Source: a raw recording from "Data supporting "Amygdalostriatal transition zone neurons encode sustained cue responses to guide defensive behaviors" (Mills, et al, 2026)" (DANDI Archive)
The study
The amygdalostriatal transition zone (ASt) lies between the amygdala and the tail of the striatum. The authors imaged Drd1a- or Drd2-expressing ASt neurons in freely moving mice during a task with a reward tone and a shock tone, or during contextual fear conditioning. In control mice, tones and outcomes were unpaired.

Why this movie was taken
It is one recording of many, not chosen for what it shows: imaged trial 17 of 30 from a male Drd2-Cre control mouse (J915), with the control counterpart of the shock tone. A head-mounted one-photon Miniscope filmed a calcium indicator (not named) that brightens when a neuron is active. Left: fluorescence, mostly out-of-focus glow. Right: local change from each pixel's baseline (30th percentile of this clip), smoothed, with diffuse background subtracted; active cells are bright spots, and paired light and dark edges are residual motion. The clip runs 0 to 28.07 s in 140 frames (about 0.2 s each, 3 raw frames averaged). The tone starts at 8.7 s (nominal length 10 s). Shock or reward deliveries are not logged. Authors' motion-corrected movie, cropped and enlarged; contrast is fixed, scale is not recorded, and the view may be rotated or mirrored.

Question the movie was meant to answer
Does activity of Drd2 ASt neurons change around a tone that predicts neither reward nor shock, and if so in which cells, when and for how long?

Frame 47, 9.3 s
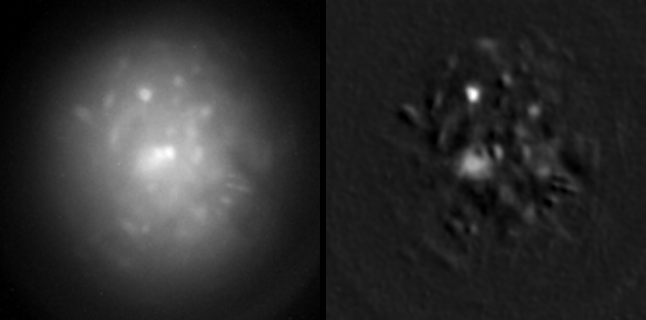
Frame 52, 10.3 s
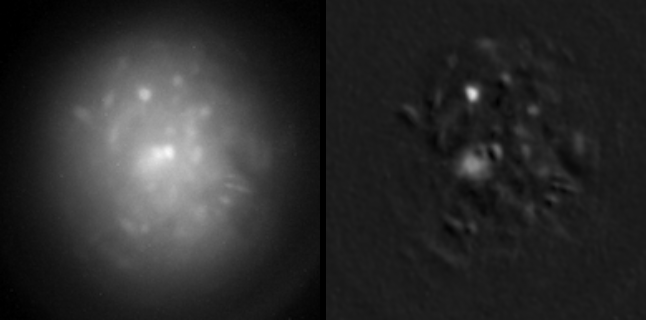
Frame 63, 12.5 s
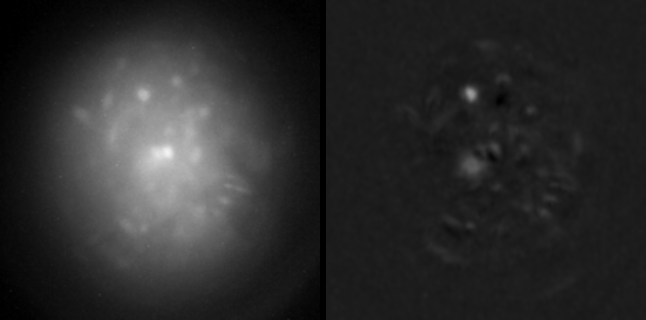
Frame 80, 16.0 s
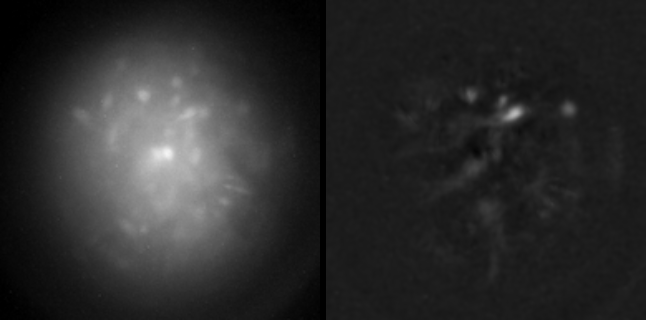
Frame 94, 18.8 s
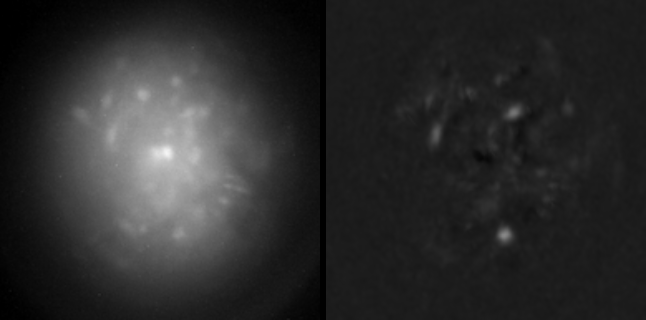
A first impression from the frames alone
The same faint source may brighten at both tone onset and nominal tone offset. Seen in frames: the weak spot that steps up in the first frames of sound (8.7-9.3 s) and is almost lost by 10.3 s seems to have a counterpart at 18.8-19.2 s. That second spot is faint and compact, lies at nearly the same place once the small field displacement at 9.3 s is allowed for, and is still weakly visible at 20.0 s. The nominal tone end is 18.7 s. The notes treat the onset spot as a single occurrence and do not mention the second one. Established knowledge: onset-plus-offset responses are common in auditory pathways. Inference: one Drd2 neuron may receive sound-edge input even though the tone predicts nothing. Both steps are small, the position match is read from contact sheets, and the field was still shifting at onset.

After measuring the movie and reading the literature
One spot flashes when tone starts, stops
In one trial from one mouse for which a tone predicted nothing, one of 46 active spots, possibly a single neuron near the amygdala, brightened as the tone began and again when it was due to end; whether sound caused it is untested.

The decisive test, whether the same spot responds on other tones, could not be run because only one trial of this mouse is available. What follows rests on one onset and one nominal offset.

Within that limit the first reader's observation is right. One of 46 active sites brightens within a frame or two of both tone edges. The two brightenings have the same width and centres that agree within about 1 px under two registrations. The trace is flat until 8.68 s, steps up by 8.89 s, falls to about half in under a second with a weak residual, and steps again between 18.58 and 18.98 s. Its largest steps all lie at these edges.

The usual artefacts do not explain it. The field shift peaks before the first step and is small at the second; uncorrected traces show both steps. Whole-field light does rise in the same two frames, in frame 45 more than anywhere else in the clip, and I cannot say why. But it lasts one frame, similar flicker at 3.0 s brings no such event, and the spot lasts seconds. One neighbour also rises slightly at offset. One-photon imaging could merge two cells at different depths.

Chance is the strongest rival. None of 71 false tone times gave such a site, at any of 21 threshold and window settings, but shuffled event times gave one in 1.5-4.8% of runs. Over six movies the chance is roughly 8%, and the spot was chosen after being seen. Five other mice showed none, though 40 of 50 planted examples were found in them.

A link to the tone edges is therefore likely but unproven, about 65%. Hearing the edges is one cause; a small orienting movement is another, since recorded speed leaves zero around both. Fast early movement without an event argues against locomotion only. Cell identity and pathway are untested.

The source paper stresses sustained learned threat responses and says they are not simply sensory because unpaired controls lack them. That speaks against a common sensory response, not against one rare cell. I found no offset response in the passages read; heatmaps could not be inspected. The nearest result I opened is in the neighbouring tail of the striatum, where direct-pathway neurons show a learned offset component when shock is omitted. An offset pathway also reaches the lateral amygdala. What is left as new is a candidate: one Drd2-Cre source in the ASt marking both edges of a tone that predicts nothing.

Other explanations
1. Coincident spontaneous transients, about 30%. For: 1.5-4.8% chance within the movie, roughly 8% over six movies, spot chosen post hoc. Against: sharp timing at both edges and an otherwise quiet trace.

2. Orienting, arousal or small movement at the edges, about 20%. For: binned speed goes 0, 6, 12 px/s around onset, then 0 for five bins, then 10 and 8 around 18.2-21 s (record). Against: 83-110 px/s early in the clip without an event. Not separable with 1.4 s bins.

3. Residual motion, focus or interpolation by registration, under 3%. The shift precedes the first step and is small at the second; uncorrected traces show both steps.

4. Illumination flicker, under 3% for the spot. For: whole-field light rises 1.47% in frame 45, the largest flicker of the clip, and 0.65% in frame 95; the frame-45 rise follows the mean image (r=0.82). Against: rises of 1.23% at 3.0 s and 0.97% at 19.6 s occur without a matching event; the spot's changes correlate weakly with flicker elsewhere (r=0.09); it lasts seconds. The flicker itself is unexplained.

5. Two sources overlapping in depth or within about 1 px, about 7%. One-photon imaging cannot exclude this.

6. Unlogged shock at 18.7 s: unlikely, since control shocks were explicitly unpaired.

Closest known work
Nearest opened paper: PMC12139847, fibre photometry in the tail of the striatum. Threat-conditioned mice show tone-onset peaks in direct- and indirect-pathway neurons, and an additional 'offset component' in direct-pathway neurons when shock is omitted; tones gave no detectable response in naive mice. Same: onset and offset components to a long tone next door to the ASt. Different: bulk, learned, direct-pathway offset. Left as new: a candidate single Drd2-Cre ASt source with both, in an unpaired mouse, in one trial.

PMC13592531 (opened in part; the source): same region, cells and recordings; sustained learned responses, no offset response in passages read.

PMC9532017 (opened in part): tail-of-striatum units in naive mice, D1 and non-D1, with onset, delayed, or sustained responses outlasting the sound.

PMC10636191 (opened in part): auditory striatum calcium responses to tones, including unpaired ones; D1 and D2 not separated; no offset response in passages read.

PMC7217448 (opened in part): offset pathway through MGD and auditory cortex to lateral amygdala in rats; a possible input.

PMC13725235 (abstract only, not opened): offset responses, often with onset in the same neuron, in cochlear nucleus, inferior colliculus, medial geniculate and auditory cortex.

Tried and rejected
A raw difference search without event selection was dominated by motion and other cells: the true pair ranked third in amplitude, tied in z with a motion period. A stricter scan missed the main spot and found only 3/12 and 7/12 planted ones, so its negatives were discarded. The final scan was relaxed after that failure; it finds 49/60 planted spots, and its p value is descriptive. Varying its threshold and window did not change the outcome. Of 320 false tone times over the six movies one gave a two-edge site, in the J650 movie. Exponential decay fits hit their bounds and are not used. In the main movie two further sites have events near nominal offset but none at onset, e.g. x=262, y=160 at frame 95. My first version called five of six neighbours flat; (190,215) also rises slightly at offset. First script failed on a missing module.

Could processing have produced it? The 3-frame averaging limits timing to 0.2 s but cannot make a step lasting seconds. The right panel's smoothing, background subtraction and percentile baseline were avoided by using the left panel. The authors' own motion correction cannot be undone here. One-photon projection through depth can merge cells. The excerpt is 28 s of one trial, so the lack of other events is known only for that window.

